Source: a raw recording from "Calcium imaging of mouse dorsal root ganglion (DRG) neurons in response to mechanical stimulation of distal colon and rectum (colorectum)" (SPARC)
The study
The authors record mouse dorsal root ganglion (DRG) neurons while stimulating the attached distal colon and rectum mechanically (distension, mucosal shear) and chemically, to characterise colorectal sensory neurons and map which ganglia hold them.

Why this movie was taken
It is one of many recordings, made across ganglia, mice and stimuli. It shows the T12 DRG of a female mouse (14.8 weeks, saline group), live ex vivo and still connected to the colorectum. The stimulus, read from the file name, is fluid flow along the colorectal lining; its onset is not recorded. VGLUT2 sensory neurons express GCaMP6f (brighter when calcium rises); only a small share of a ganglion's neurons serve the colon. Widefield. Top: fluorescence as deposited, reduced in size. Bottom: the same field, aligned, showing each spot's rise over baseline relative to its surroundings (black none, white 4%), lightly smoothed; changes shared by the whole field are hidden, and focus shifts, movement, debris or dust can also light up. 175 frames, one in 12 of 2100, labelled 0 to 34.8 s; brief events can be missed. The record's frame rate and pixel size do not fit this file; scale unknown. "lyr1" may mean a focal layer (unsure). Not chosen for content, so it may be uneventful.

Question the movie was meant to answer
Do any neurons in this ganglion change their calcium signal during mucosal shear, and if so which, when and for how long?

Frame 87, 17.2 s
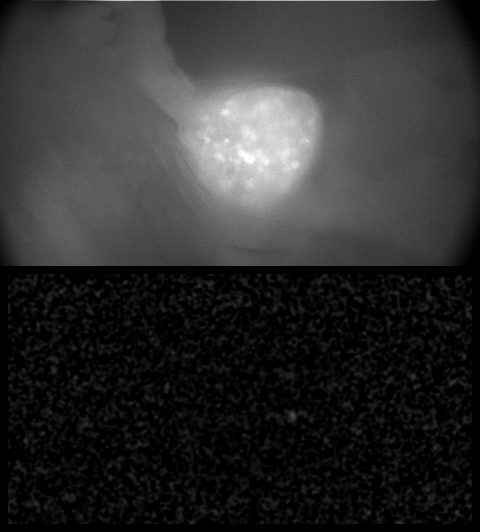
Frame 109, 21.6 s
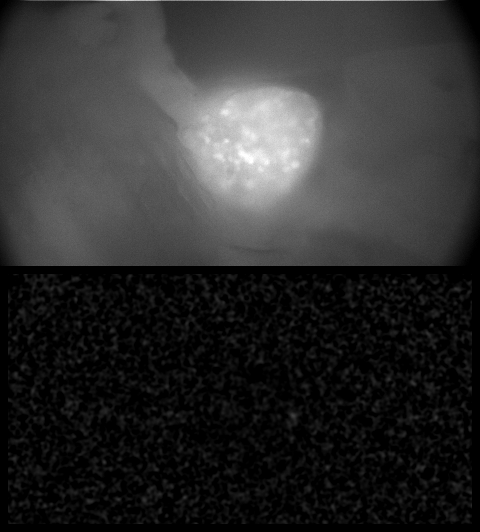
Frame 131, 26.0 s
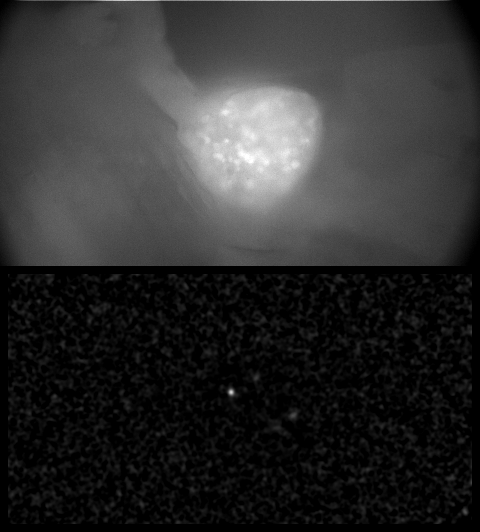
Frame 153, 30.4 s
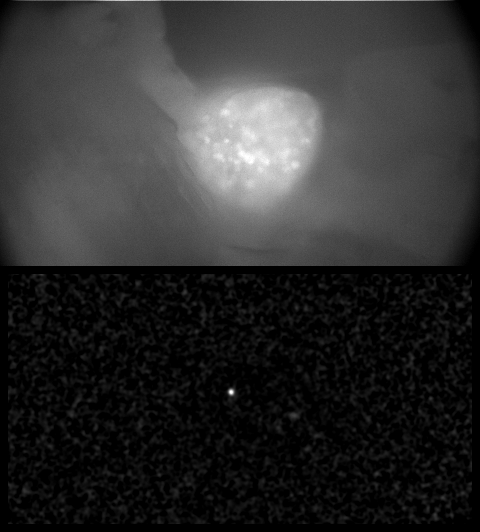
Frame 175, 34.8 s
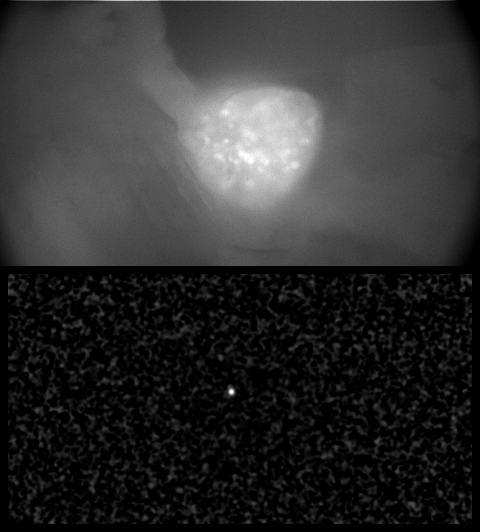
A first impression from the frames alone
One neuron switches into a raised-calcium state that lasts at least ten seconds with no sag. Seen: a compact, fixed, soma-sized signal appears at about 24.6 s, levels off near 27.5 s and is still creeping up, at about 6% over its earlier level, when the movie ends. Other spots rise and fall during this time, so shared movement explains it poorly. Known: GCaMP6f in lumbosacral DRG somata falls back within 1-2 s of a spike [PMC6513768]. Inference: calcium supply keeps matching removal. A slowly adapting mucosal afferent, spontaneous tonic firing, and store release or slow clearance would all look like this. Without adaptation or recovery, it may be an intrinsic bistable state rather than an encoding of flow. Flow onset is unknown, so a link to shear is not shown.

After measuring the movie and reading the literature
One ganglion neuron brightens and stays bright
One small sensory neuron raised its calcium and held it for the last ten seconds of the film, but in another film the same cell rose and came back down, so a permanent switch is not supported, and neither a link to fluid flow nor the cause is shown.

Tests of cause could not be run here: no voltage, no drug, no stimulus log, no film known to be unstimulated. What follows separates what is seen from what is inferred.

Seen. A small round neuron in the nerve-side half of this T12 ganglion brightens late in the film. The core rises from about 197 to 208 grey levels while its ring stays level. The rise starts near 24.4 s, has a time constant of 1.1 s, and holds at about 5% over its disc, with a slight upward drift, until the file stops. The field moves less than 0.2 pixel, and keeping one frame in 12 cannot create a step this long. The observation stands, but 'without recovery' only means that the film ended.

The interpretation does not stand. In lyr0_2 the same soma, within a quarter of a pixel, rises to 3.2%, falls to 0.8%, rises to 4.0% and returns to baseline. One of these two larger bouts recovers fully, the other mostly. It is flat in the other four films, where an injected copy of the event is readily found. A cell that leaves the raised state gives no specific reason to invoke bistability, though one ganglion cannot exclude it.

Mechanism is inferred. A 1.1 s rise to a flat level is what GCaMP6f, which clears in 1-2 s (PMC6513768), should show when a steady source begins. The plateau is no rougher than baseline; simulated regular firing at 4-8 Hz fits, 2 Hz or irregular firing does not. Two results go against simple firing: that rate is at or above the ~5 Hz quoted for colorectal afferents, and decay in lyr0_2 is slow, about 5 s. Non-spike calcium therefore stays open. Other cells also hold for seconds.

A link to flow is weak. Of three shear-labelled films, only lyr2_3 shows an abrupt shift of the ganglion at frame 25 that reverses at 133, probably flow on and off. If the main film ran on that schedule, the rise came about 20 s late and outlasted flow by 8 s. A lock to distension in lyr0_2 holds for two steps chosen afterwards (p=0.017), fails for all four (p=0.28), and bout one begins before its step.

I favour a temporary bout of raised calcium (75%), with steady firing as its cause at about 50%. Nearest is PMC6625980: spontaneous transients of about 5.8 s in a minority of DRG neurons. Only the length of this hold, in one cell, is left as new. The source text I read does not report it, and its 0.3-5 Hz filter would probably remove it. The full 2100 frames and tetrodotoxin on the ganglion would help decide.

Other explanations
SHEAR RESPONSE, about 8%. For: file label. Against: lyr2_3 has an abrupt 0.9 px shift at frame 25 that reverses at 133, which I infer is flow on and off; the main movie and lyr0_3 lack it (≤0.03 px), so 1 of 3 shear-labelled movies carries it. Either little flow arrived or it did not move the tissue. On that borrowed schedule the rise comes about 20 s after onset and continues 8 s past the end. The soma is flat in 2 of 2 other shear-labelled movies. Mucosal afferents are described as silent at rest with brief bursts (PMC6288476).
LOW-PRESSURE DISTENSION RESPONSE, about 7% (explains lyr0_2, not the main movie). For: the two larger bouts overlap motion-inferred steps 1 and 2, p=0.017, pair picked after seeing the trace; bout 2 falls close to step-off. Against: all four steps r=0.30, p=0.28; no rise on 2 of 4 steps; bout 1 starts at frame ~19, before its step at 26; none in 4 steps in lyr1_2 (same plane) or 3 tested in lyr2_2.
INTRINSIC BISTABLE STATE, about 5%. Not excluded in a loose sense, since bouts of varying length occur; nothing specific supports it, and the return to baseline removes the first reader's reason.
CALCIUM OVERLOAD / DAMAGE, about 3%. Recording order is unknown; if lyr0_2 was recorded first, the main plateau could be terminal.
MOTION, FOCUS, DEBRIS, about 2%.

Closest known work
NEAREST: PMC6625980 (opened, passages): GCaMP6s in DRG; 14.1% of neurons in quiet awake mice show spontaneous transients of 5.8 ± 0.4 s, 4.3% under anaesthesia. Same: seconds-long unprompted rises in a minority of DRG neurons. Differs: in vivo, slower indicator, not a colon-attached ex vivo T12. LEFT AS NEW: only a flat hold of at least 10 s in one GCaMP6f soma of that preparation, cause unknown.
PMC6513768 (opened): GCaMP6f, same lab, L5-S1; single spikes return in 1-2 s, summation above 0.5 Hz, raised level at 8 Hz. It explains how firing could make a plateau; driven, not spontaneous.
PMC7991386 (opened): same kind of rig and summation result; no such event reported in what I read.
PMC11017743 (opened, passages): spontaneous GCaMP6s activity in inflamed mice; nerve lidocaine reveals the true lower baseline. Differs: inflammation, L4.
PMC6288476 (opened, passages): review; mucosal afferents silent at rest, brief bursts.
PMC6709205, PMC5106201, PMC6529466: search hits, not opened.

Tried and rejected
Alignment script failed once and was rerun. Motion, focus, saturation and neighbour bleed do not explain the rise. Distension lock: not established. First-bout decay fit did not converge. An earlier roughness figure (plateau 0.24, baseline 0.32) made the plateau look quieter; matched 33-frame windows give 0.30 against 0.23-0.34, so it is not quieter. An earlier simulation put 4 Hz as marginal; with measured noise and a second time constant 4 Hz is allowed. My earlier statement that both lyr0_2 bouts fully recover was too strong and is corrected.
CONTROL: the main-movie event added to the four flat movies is detected at 72-83 MADs, at 34-39 after blur, and at 16-20 when blurred and halved; the real soma shows at most 0.53% smoothed rise. This does not cover a cell fully out of focus in lyr2.
Not run: L2, L6 and T13 movies (five-movie limit); full 2100-frame trace; drug tests.

